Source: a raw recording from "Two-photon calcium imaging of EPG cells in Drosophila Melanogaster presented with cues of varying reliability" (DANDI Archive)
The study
Head-fixed Drosophila walk on an air-supported ball during two-photon calcium imaging of EPG (head-direction, or compass) neurons, with a bright stripe and/or wind as direction cues. It asks how cue reliability shapes the head-direction signal and how cues are combined and learned.

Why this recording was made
One of many flies and blocks. Adult female fly 37 (60D05/GCaMP7f) has wind as its only direction cue, in closed loop (it moves with the fly's own turns), after a block pairing stripe and wind. The protocerebral bridge runs across the frame; each half maps the full circle of directions. GCaMP7f brightens with calcium. Top: fluorescence, mean of 12 planes. Bottom: rise above each pixel's 20th percentile in the clip; leftover brain movement also shows. 183 frames, 0 to 59.5 s, about 0.33 s apart, each averaging 3 volumes; in-plane motion corrected, smoothed, rotated, possibly mirrored; no scale. Excerpt chosen for most turning among three random stretches. Cumulative heading, sampled every 1.5 s: -68° at 7.5 s, 165° at 10.5 s, -28° at 16.5 s, -72° at 24 s, -179° at 36 s, -76° at 39 s, 21° at 45 s, -50° at 52.5 s, -48° at 58.5 s.

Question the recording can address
Where is calcium activity in the bridge, and does it change as the fly turns with only wind as a cue?

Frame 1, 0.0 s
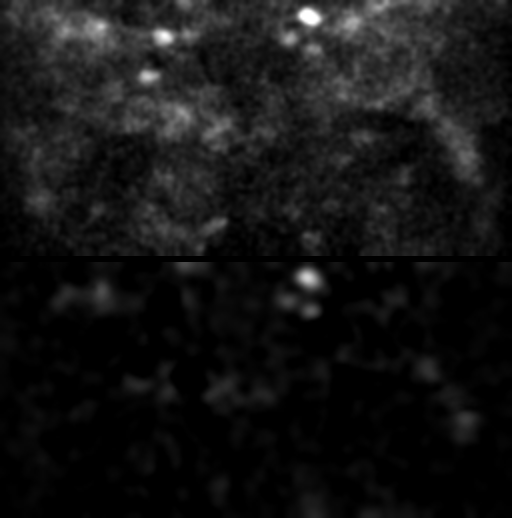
EPG neurons are the fly's compass cells. Each has dendrites in one wedge of the ellipsoid body and sends an axon to one glomerulus of the protocerebral bridge, the structure filmed here. Recurrent excitation and broad inhibition normally confine activity to one bump on the ring. Because each bridge half repeats the whole circle, that bump should appear twice, and both copies should slide the same way along the bridge as the fly turns. Turning signals from other neurons push the bump, while sensory cues anchor it through plastic inhibitory synapses. Here wind, which reaches the compass from the antennae, is the only external cue after a block of pairing with the stripe, so the test is whether the bump still follows turning.

At this moment calcium is low and patchy. GCaMP7f is modestly raised in inner glomeruli of one half, near the midline, and toward the outer end of the other. That arrangement fits two copies of one bump, though a single noisy frame cannot establish it. The compact spots above the bridge are probably EPG cell bodies. A cluster near the midline is above its own baseline, whereas two bright ones on the other side are not, so their brightness is mostly resting fluorescence.

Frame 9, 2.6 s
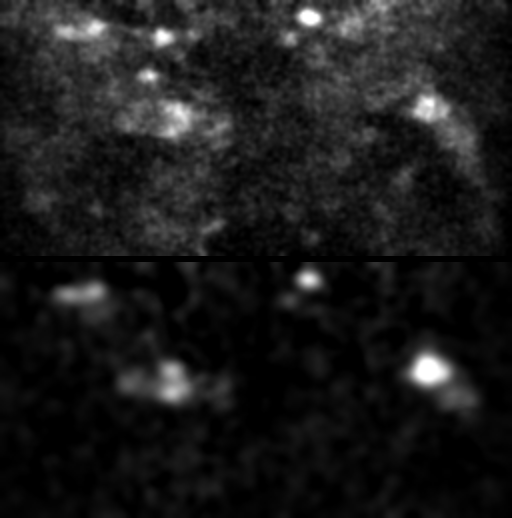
The compass has gone from weak, diffuse activity to a clear bump, with one copy in each half of the bridge. Through 1.3 s calcium only flickered. From 1.6 s GCaMP7f climbs in mid-bridge glomeruli of one half and, slightly later but more steeply, at the shoulder of the other. Two distant sites rising together fits one heading represented twice, strengthening the earlier reading. Brain movement is unlikely, because neighbouring cell bodies stay in place.

The faint early patches lay nearer the midline in one half and further out in the other, so the bump may have slid a short way in the same direction along both. The rise in strength is far clearer than the shift. A pair of probable EPG cell bodies brightens from 2.3 s as a smaller one near the midline fades, suggesting that a different set of neurons is being recruited.

The fly's heading was steady until 1.5 s (-1°) and reached -62° by 3.0 s, so the bump rose as the fly turned. In other flies EPG bumps strengthen with turning speed (PMC5440168), so turning input probably raised this one.

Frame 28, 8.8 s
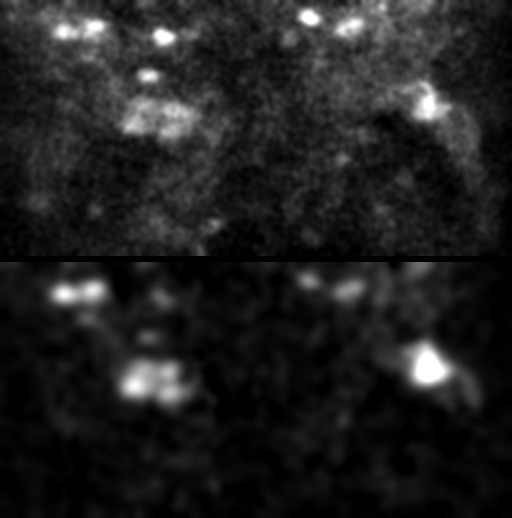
The compass bump moved back and forth along the bridge, with both copies shifting together. At 3.9 s it flicked toward the midline in one half and down the outer arm in the other. By 4.6 s it had swung the other way: GCaMP7f spread into a more lateral glomerulus in one half and concentrated at the opposite shoulder as its outer arm dimmed. By 6.9 to 7.8 s a glomerulus nearer the midline lit up in the first half and the outer arm in the second, both copies weaker and broader. Between 7.8 and 8.8 s they moved back, and the bump became strong and compact. Opposite shifts relative to the midline are what one heading mapped twice predicts, and cell bodies stayed in place, arguing against brain movement.

The sustained shifts match the fly's turns in direction. The bump went toward the first half's midline as heading fell from -31° (6.0 s) to -68° (7.5 s), and away from it as heading rose from -62° (3.0 s) to -28° (4.5 s) and from -68° to 91° (7.5 to 9.0 s). Turning input is probably pushing it, though wind would predict the same direction. Size fits less well: the last shift spans roughly one glomerulus, about 45° in the known map, against a 159° turn.

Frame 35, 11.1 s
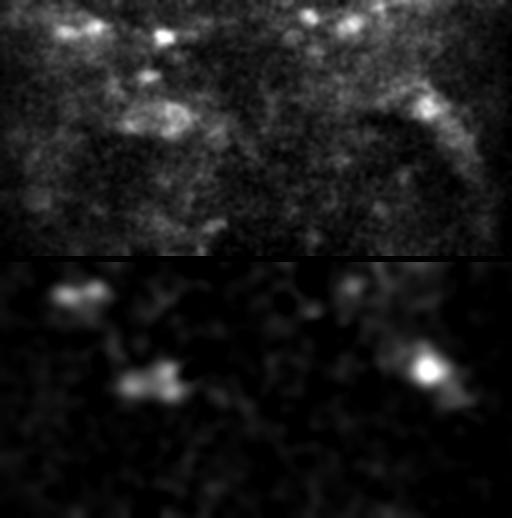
The compass bump peaked, then weakened while staying in nearly the same glomeruli, although the fly kept turning. At 9.2 to 9.5 s GCaMP7f was strongest in the more lateral glomerulus of one half and at the shoulder of the other. By 10.1 s the lateral glomerulus had lost its lead over its inner neighbour while the opposite outer arm regained some signal, a slight shift in the same direction along both halves, well under one glomerulus. A thin process from the paired cell bodies to the bump brightened and then faded with it, strengthening their identification as active EPG neurons.

The fly turned 233° between 7.5 and 10.5 s (-68° to 91° to 165°), about five glomeruli in the known map. The bump moved about one and then slipped slightly back during the last 74° of that turn. The glomeruli it should have reached stayed dark, yet they light up in this fly's stripe recording, so missing label does not explain it. GCaMP7f decay might blur the bump but should not hold it in place this long. Probably neither turning input nor wind was moving the bump in full proportion here.

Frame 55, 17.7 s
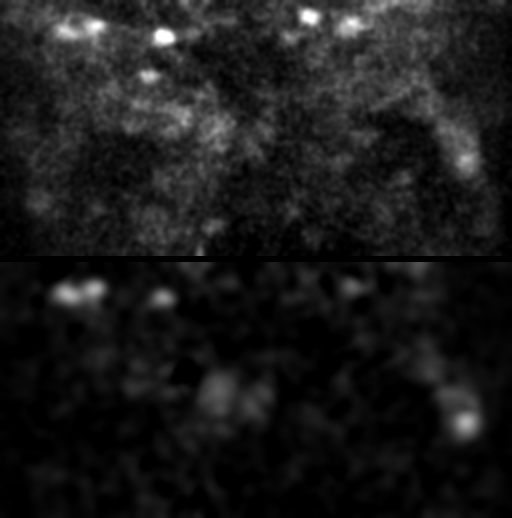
The compass bump faded while the fly held still, revived with the next turn, and moved only near that turn's end. From 11.1 to 13.4 s it dimmed in place while heading stayed at 161 to 165°. From 13.7 s it brightened sharply at the same sites as the fly turned back, with a brief spread toward the midline and outer arm at 14.4 to 15.0 s that had reversed by 16.0 s. Between 16.7 and 17.7 s those glomeruli went nearly dark, while GCaMP7f rose toward the midline in one half and down the outer arm in the other. Both copies moved the same way, one to two glomeruli. A different probable EPG cell body brightened without moving, so new neurons were recruited; the first pair stayed bright, perhaps because somatic calcium clears slowly.

The rapid loss at the old site supports the view that indicator decay did not hold the bump earlier. Heading fell 189° between 13.5 and 16.5 s, yet the bump had no net shift, and then it jumped during a turn of only about 31° (-28° at 16.5 s, -59° at 18.0 s). The jump therefore outran the turn then under way. It may be a delayed update from turning or a correction from wind.

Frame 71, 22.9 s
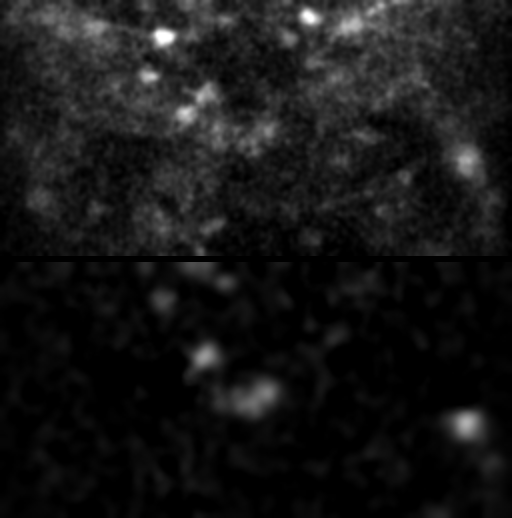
The compass finished its jump by about 18.3 s and now holds its new heading, with a slow, uneven drift. GCaMP7f stays in inner glomeruli of one half and the outer arm of the other. From 19.3 to 21.2 s both copies partly spread back toward the old site. By 22.9 s the inner copy had shifted closer to the midline while the outer copy was compact again, so the net shift in the first half is about one glomerulus or less.

The fly was nearly still, turning only from -59° at 18.0 s to -72° at 22.5 s. The net drift has the direction earlier turns predict, but the brief spread back has no matching turn. Heading was also -68° at 7.5 s, when the bump lay one to two glomeruli further from the midline. The offset between bump and heading therefore changed during the large turn in between, so neither wind nor turning input held it fixed.

The paired cell bodies faded over about 2 to 3 s, supporting slow somatic calcium clearance. A compact spot just above the inner copy brightened, probably the soma or neurite of a newly recruited neuron.

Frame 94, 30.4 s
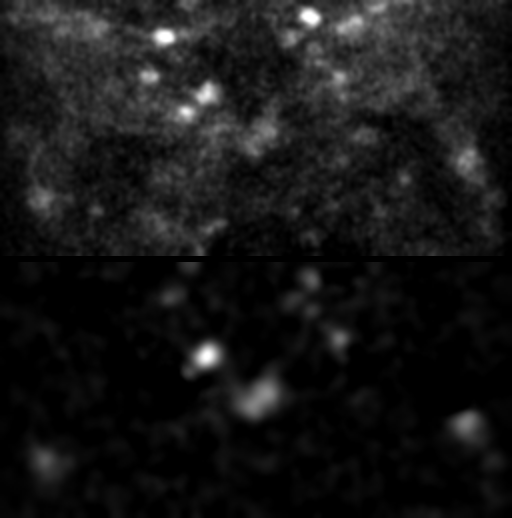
The compass still holds its heading, but the bump now sits at the edge of the map. GCaMP7f stayed in the glomeruli by the midline and in the outer arm of the opposite half. At 26.8 to 28.4 s the bump strengthened and both copies spread back, away from the midline in the first half and toward the shoulder in the second, then narrowed again by 30.4 s. The fly had been still at -72° until 25.5 s, then reached -102° at 27.0 s and -57° at 28.5 s. Turning therefore broadened and strengthened the bump without carrying it along; a negative turn should have pushed it the other way.

A weaker third patch at the outer end of the first half appears faintly from 27.5 s and is clear by 30.4 s. Because each half repeats a full circle, a bump sliding off the midline end should reappear at that outer end. The midline patch also has a second lobe, probably the innermost glomerulus of the other half, and in this fly's stripe recording that glomerulus and the outer-end one rise and fall together. Activity therefore probably straddles the seam in both halves rather than forming a second heading.

The spot above the inner copy kept brightening overall while the bump did not, supporting a soma accumulating calcium slowly. A smaller spot across the midline, visible from 26.8 s, may be another recruited EPG neuron.

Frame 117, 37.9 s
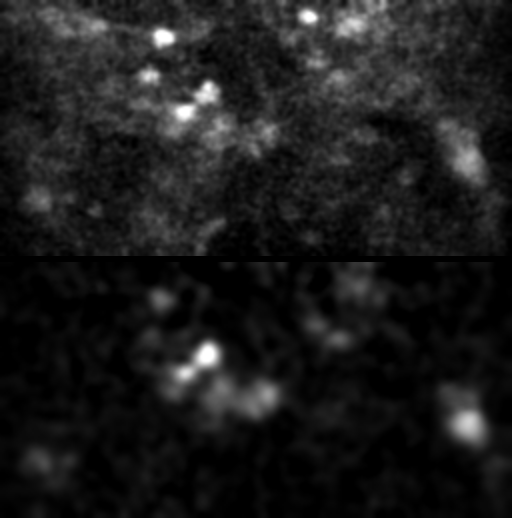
The compass bump faded in place while the fly was still, then strengthened and broadened around the map's seam as the fly turned. From 30.4 to 34.0 s, GCaMP7f fell in the midline glomeruli and opposite outer arm, and the third patch weakened, nearly vanishing by 34.7 s; heading stayed within -55 to -60°. From 34.7 to 35.3 s activity rose in the next glomerulus out from the midline and up the opposite arm, a matched shift of about one glomerulus or less. At 35.6 to 36.6 s the midline glomeruli and outer-end patch brightened together, a swing across the seam. By 37.9 s the patch had faded and activity again extended away from the seam. This co-variation strengthens the reading of one bump straddling the seam.

The fly turned 119° between 34.5 s (-60°) and 36.0 s (-179°), then came back to -129° by 37.5 s. The swing across the seam has the right direction for that turn, but the bump's centre moved under one glomerulus, not nearly three. Heading at -179° also points close to the 165° of 10.5 s, when the bump lay about two glomeruli further from the seam. Turning therefore strengthened the bump far more than it moved it. A second compact spot beside the bright soma lit up late, probably another recruited neuron.

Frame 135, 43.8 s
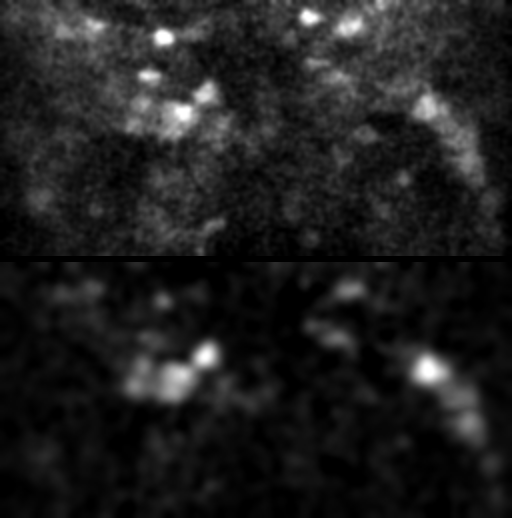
The compass held near the map's seam for about five seconds, then jumped away from it within about one second. The bump dimmed near 41.2 s, soon after a pause in turning (-76° at 39.0 and 40.5 s), and recovered as heading moved to -107° at 42.0 s. At 41.8 to 42.5 s both copies briefly spread away from the seam, then were back at the midline and outer arm by 43.2 s, a spread in the wrong direction for that turn. By 43.8 s the midline glomeruli were nearly dark, more lateral ones had lit up, and the opposite copy peaked at the shoulder. Activity still trailing down that arm may be indicator decay or a broad bump. The outer-end patch is fading, as the seam reading predicts.

The jump reverses the one at 17.7 s. Heading goes from -62° at 43.5 s to 21° at 45.0 s, 83° in the direction that moved the bump away from the midline before, and a shift of about two glomeruli would match it, so turning input probably drove it. Wind would predict the same. The soma above the inner copy stayed bright, consistent with slow somatic clearance.

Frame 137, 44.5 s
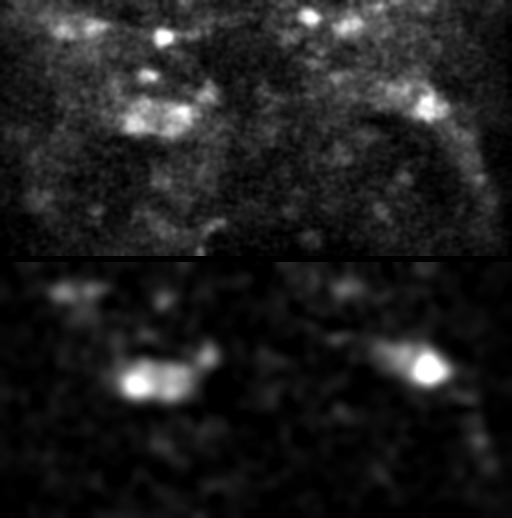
The compass is still completing its jump, sliding further the same way along both bridge halves while the bump sharpens. In the first half, GCaMP7f rises in the lateral glomerulus until it overtakes its inner neighbour. In the other half, the shoulder strengthens and activity spreads from it toward the midline as the outer arm dims to a trace. The extra shift is about one glomerulus or less. The arm's fading within 0.7 s suggests that its trailing signal was the old bump dying away, through indicator decay and falling activity.

The paired cell bodies brighten again, with a faint process below them at 44.1 s. If they are the earlier pair, the same EPG neurons are being re-recruited as the bump returns to their glomeruli. The compact spot above the inner copy dims markedly, faster than I expected for a soma, so it may be a neurite.

Heading reaches 21° at 45 s, so continued turning probably drives the shift. Its direction alone cannot separate turning input from wind.

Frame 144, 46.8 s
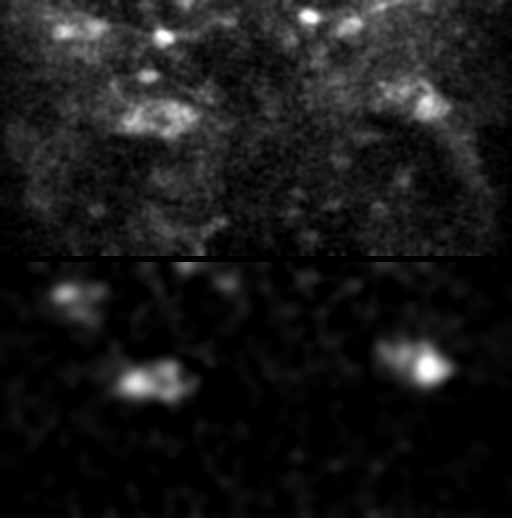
The compass has finished its jump and is holding the new heading, with the bump narrow at first and then weakening in place. From 44.8 to 46.1 s GCaMP7f stays concentrated in the lateral glomerulus of one half while its inner neighbour dims, and the opposite copy stays at the shoulder with the outer arm back at baseline. By 46.8 s the lateral peak has fallen and the two glomeruli are more even, but the shoulder shows no clear matching shift, so this is probably loss of strength rather than movement. The fly has stopped turning (21° at 45.0 s, 20° at 46.5 s), so turning input has probably eased, leaving recurrent excitation to sustain the bump.

The bump lay within about a glomerulus of these sites at 16.5 s too, when heading was -28°, and at 3 to 6 s, when it was -62° to -28°. That fits wind anchoring only loosely, and 165° at 10.5 s does not fit at all.

The spot above the inner copy fades over about 2 s, so it could be a soma after all. One of the paired cell bodies stays bright as its partner dims, suggesting they belong to differently tuned neurons.

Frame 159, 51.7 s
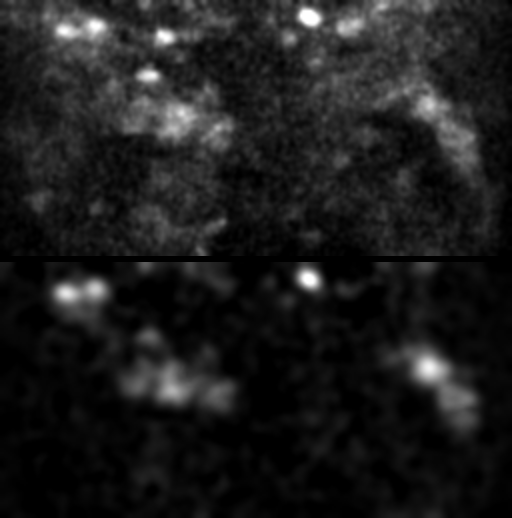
The compass held its heading for about four seconds, then began another move back toward the map's seam. From 46.8 to 50.0 s the bump stayed at its sites while its strength sagged and partly recovered; the fly was still (18° at 48.0 s, 17° at 49.5 s). By 51.0 s, as heading reached -4°, the bump was strong and compact again. By 51.7 s the first half's peak had passed to the inner neighbour, with GCaMP7f newly raised in a glomerulus nearer the midline, while activity ran down the opposite outer arm from a still-bright shoulder. The bump is broad, either because old glomeruli are still firing or because their calcium is still decaying as new ones are recruited.

This reverses the 43.8 s jump, and heading falls from 17° at 49.5 s to -50° at 52.5 s, so bump direction again matches turn direction. That supports turning input, but wind would predict the same. A probable EPG cell body across the midline rose slowly from about 48.4 s, before the shift, then jumped with it, and the dimmed member of the pair brightened, consistent with new neurons being recruited.

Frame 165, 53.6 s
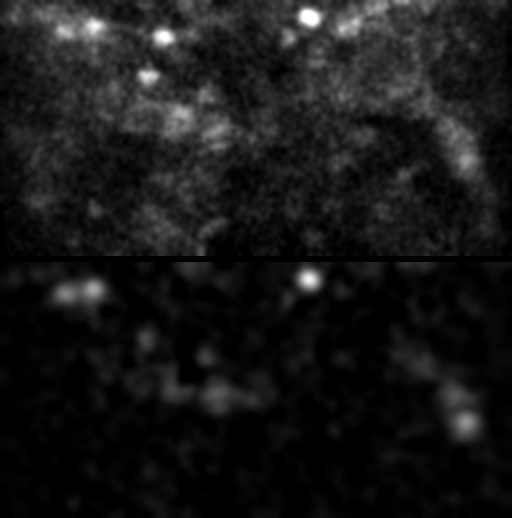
The compass has completed its move toward the map's seam, mainly by silencing the old glomeruli while the new ones stay only modestly active. The shoulder held its GCaMP7f signal through 52.3 s, then fell to a trace by 53.6 s as the far part of the outer arm rose and took over. In the other half, the lateral glomeruli dimmed and the peak passed to a glomerulus nearer the midline. The sustained shoulder means that EPG neurons there were probably still active, not just decaying. Broad inhibition probably then suppressed them as the bump settled.

The bump has shifted between one and two glomeruli since 51.0 s, against a 46° turn (-4° to -50° at 52.5 s). Its second half came after the fly had stopped, since heading was still -49° at 54.0 s, so the compass lagged the turn or was still being pulled by wind. Heading near -50° does not have a fixed place on the bridge: the bump lay nearer the midline at -55° (30 to 33 s) and further from it at -62° (3.0 s). The bump is now weaker, probably because turning has eased. The paired cell bodies dim, while the one across the midline stays bright.

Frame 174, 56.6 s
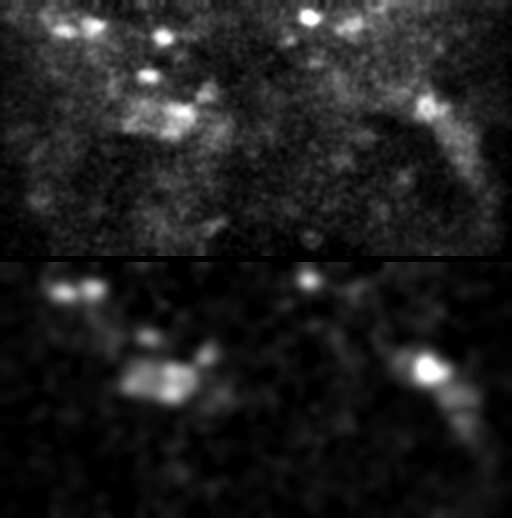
The compass bump nearly collapsed at its place by the map's seam while the fly was still, then revived and swept away from the seam, reversing the move completed at 53.6 s. Until 54.9 s, GCaMP7f faded near the midline and in the far outer arm. Weak activity returned at 55.6 s, and by 56.2 s it spanned neighbouring glomeruli in one half and the whole arm up to the shoulder in the other. Within 0.3 s the lateral glomerulus and the shoulder surged while the trailing glomeruli dimmed, so both copies moved the same way, between one and two glomeruli.

Heading stayed at -50 to -49° from 52.5 to 55.5 s, then rose to 41° by 57.0 s, so the collapse fits stillness and the surge fits a new turn. Its direction matches the positive turn at 43.8 s, which points to turning input, though wind would move the bump the same way.

The paired cell bodies re-brighten with the jump, whereas the spot above the inner copy had brightened during the fade and is still bright.

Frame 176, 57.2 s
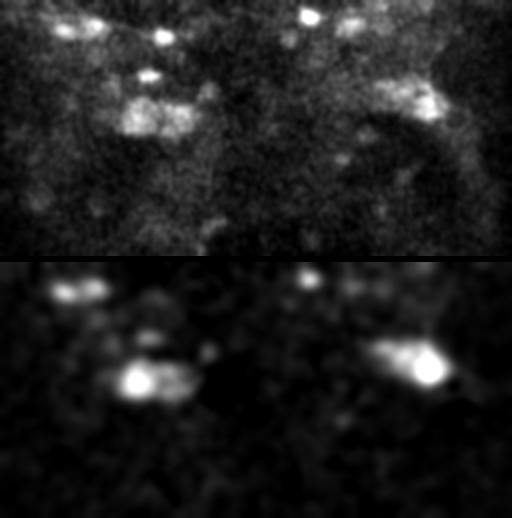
The compass bump is still sliding away from the map's seam, narrowing and strengthening as it goes. In the first half the two active glomeruli were nearly even at 56.6 s, the lateral one took the lead by 56.9 s, and the inner neighbour had weakened by 57.2 s. In the other half the outer arm fell almost to baseline within 0.6 s, while GCaMP7f grew at the shoulder and spread toward the midline. The extra shift is about one glomerulus or less, so the sweep seen at 56.6 s was still under way. Since 55.5 s the fly has turned 91°, to 41° at 57.0 s, which the whole sweep matches in direction and rough size.

Broad inhibition is probably silencing the trailing neurons as turning input recruits the leading ones, with indicator decay setting how fast they dim. The spot above the inner copy also dims by about half within 0.3 s, too fast for slow somatic calcium, so a neurite is again plausible.

The bump now resembles its 44.5 to 46.1 s state, when heading was near 21°, so here similar headings share similar sites.

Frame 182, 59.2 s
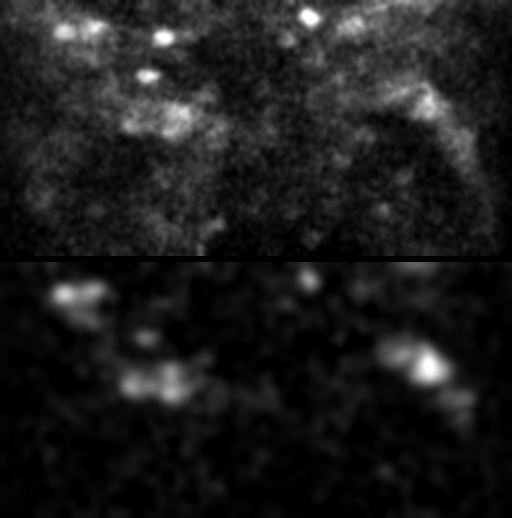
The compass held its new heading briefly, then began drifting back toward the map's seam as the bump weakened, well short of the fly's turn. Through 57.9 s the lateral glomerulus and the opposite shoulder dominated. From 58.2 s the first half's peak dimmed while its inner neighbour held up, and GCaMP7f rose in the outer arm. By 59.2 s those two glomeruli were about even, the inner slightly ahead, but the shoulder still led the arm. The shift is under one glomerulus.

The fly turned 89° back between 57.0 s (41°) and 58.5 s (-48°), about two glomeruli. The drift has the right direction but not the extent, and the bump lay much closer to the midline at -50° a few seconds earlier. The bump may lag, as it did after 52.5 s, or its offset from heading may have changed again. Turning input alone could explain the drift, and so could wind. So the bump often follows turns, but these samples do not show a stable wind anchor.

A process from the paired cell bodies toward the lateral glomerulus stayed bright until 58.8 s, then faded with that glomerulus, strengthening their identification as EPG neurons serving that site.

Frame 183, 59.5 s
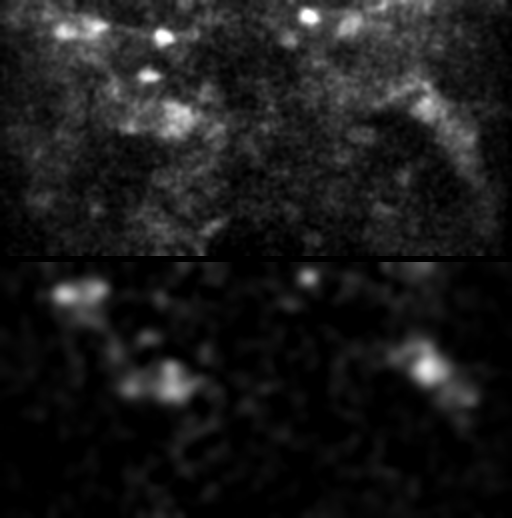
The compass bump is probably still drifting slowly toward the map's seam as the recording ends. The lateral glomerulus of the first half dims further, leaving its inner neighbour clearly ahead. Across the midline, the shoulder and the activity on its midline side weaken, while GCaMP7f in the adjoining outer arm holds up. One step this small could be flicker, but it is matched in both halves and continues the trend from 58.2 s, so the trailing neurons are probably losing drive rather than the whole bump simply fading.

The shoulder still dominates, so the bump remains short of its earlier sites near -72° and -76°. Whether wind would have pulled it the rest of the way cannot be seen.

The paired cell bodies dim only slightly as the lateral glomerulus fades, as expected if their calcium follows that site with a delay of about a second.

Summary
EPG neurons form a ring attractor: recurrent excitation and broad inhibition sustain one activity bump, which turning signals push and sensory cues can anchor. Each bridge half carries a copy. Here calcium began low and patchy (0 s), and a bump emerged in both halves by 2.6 s as the fly turned. It shifted back and forth until about 9 s, then stayed near the mid-bridge glomeruli of one half and the opposite shoulder through more than 200° of turning out and most of the way back. At 16.7 to 18.3 s it jumped to the midline glomeruli and opposite outer arm, at the map's seam, and stayed around there until 43.5 s, fading when the fly was still. It jumped away at 43.8 to 44.8 s, returned seaward at 51.3 to 53.9 s, nearly collapsed at 54.3 s, and swept away again at 56.2 to 57.5 s. It ended drifting slowly back toward the seam. Turning input probably drove several moves, while recurrent excitation probably sustained the bump between them.

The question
Calcium lies in two matched patches, one per bridge half, that shift together along the map, as 17.7, 43.8 and 53.6 s show. It changes with turning, but not reliably. Some turns are matched in direction and rough size: 43.5 to 45.0 s (-62° to 21°) and 55.5 to 57.0 s (-50° to 41°). Others are not: turns of 233° (7.5 to 10.5 s), 189° (13.5 to 16.5 s) and 119° (34.5 to 36.0 s) moved the bump by about one glomerulus or less. Counting turns over 25° between samples, the bump moved the same way in 11 of 19. In this fly's stripe recording it did so in 18 of 18, with the offset between bump and heading scattering by about 13° instead of 51°. So wind held this fly's compass much less firmly than the stripe did. This is one minute of each, with larger turns under wind and no wind-off comparison.

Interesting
First, the bump can sit through a large turn and then jump about two glomeruli within roughly a second (17.7 s). It may resist weak input until a threshold, or be reset late by wind. I am confident of the mismatch, not the cause. Frame-by-frame heading and a no-cue block would separate these.

Second, bump strength follows turning better than bump position does. It fell during every long pause (10.5 to 13.5, 30 to 34.5, 45 to 49.5 and 52.5 to 55.5 s) and rose with the next turn; the rank correlation with turn size is 0.64, above every time-shifted comparison. In other flies bump intensity also rises with turning speed (PMC5440168). Walking speed, not given here, could contribute; regressing strength on forward and turning speed would test that.

Third, probable EPG cell bodies follow the bump with a delay: one of the pair matches its glomerulus after about 1 s of smoothing, and the spot above the inner copy matches the midline glomerulus after about 3 s. That spot also halved within 0.3 s at 56.9 s, so it may mix soma and neurite. Single-cell labelling with simultaneous soma and bridge imaging would settle this.

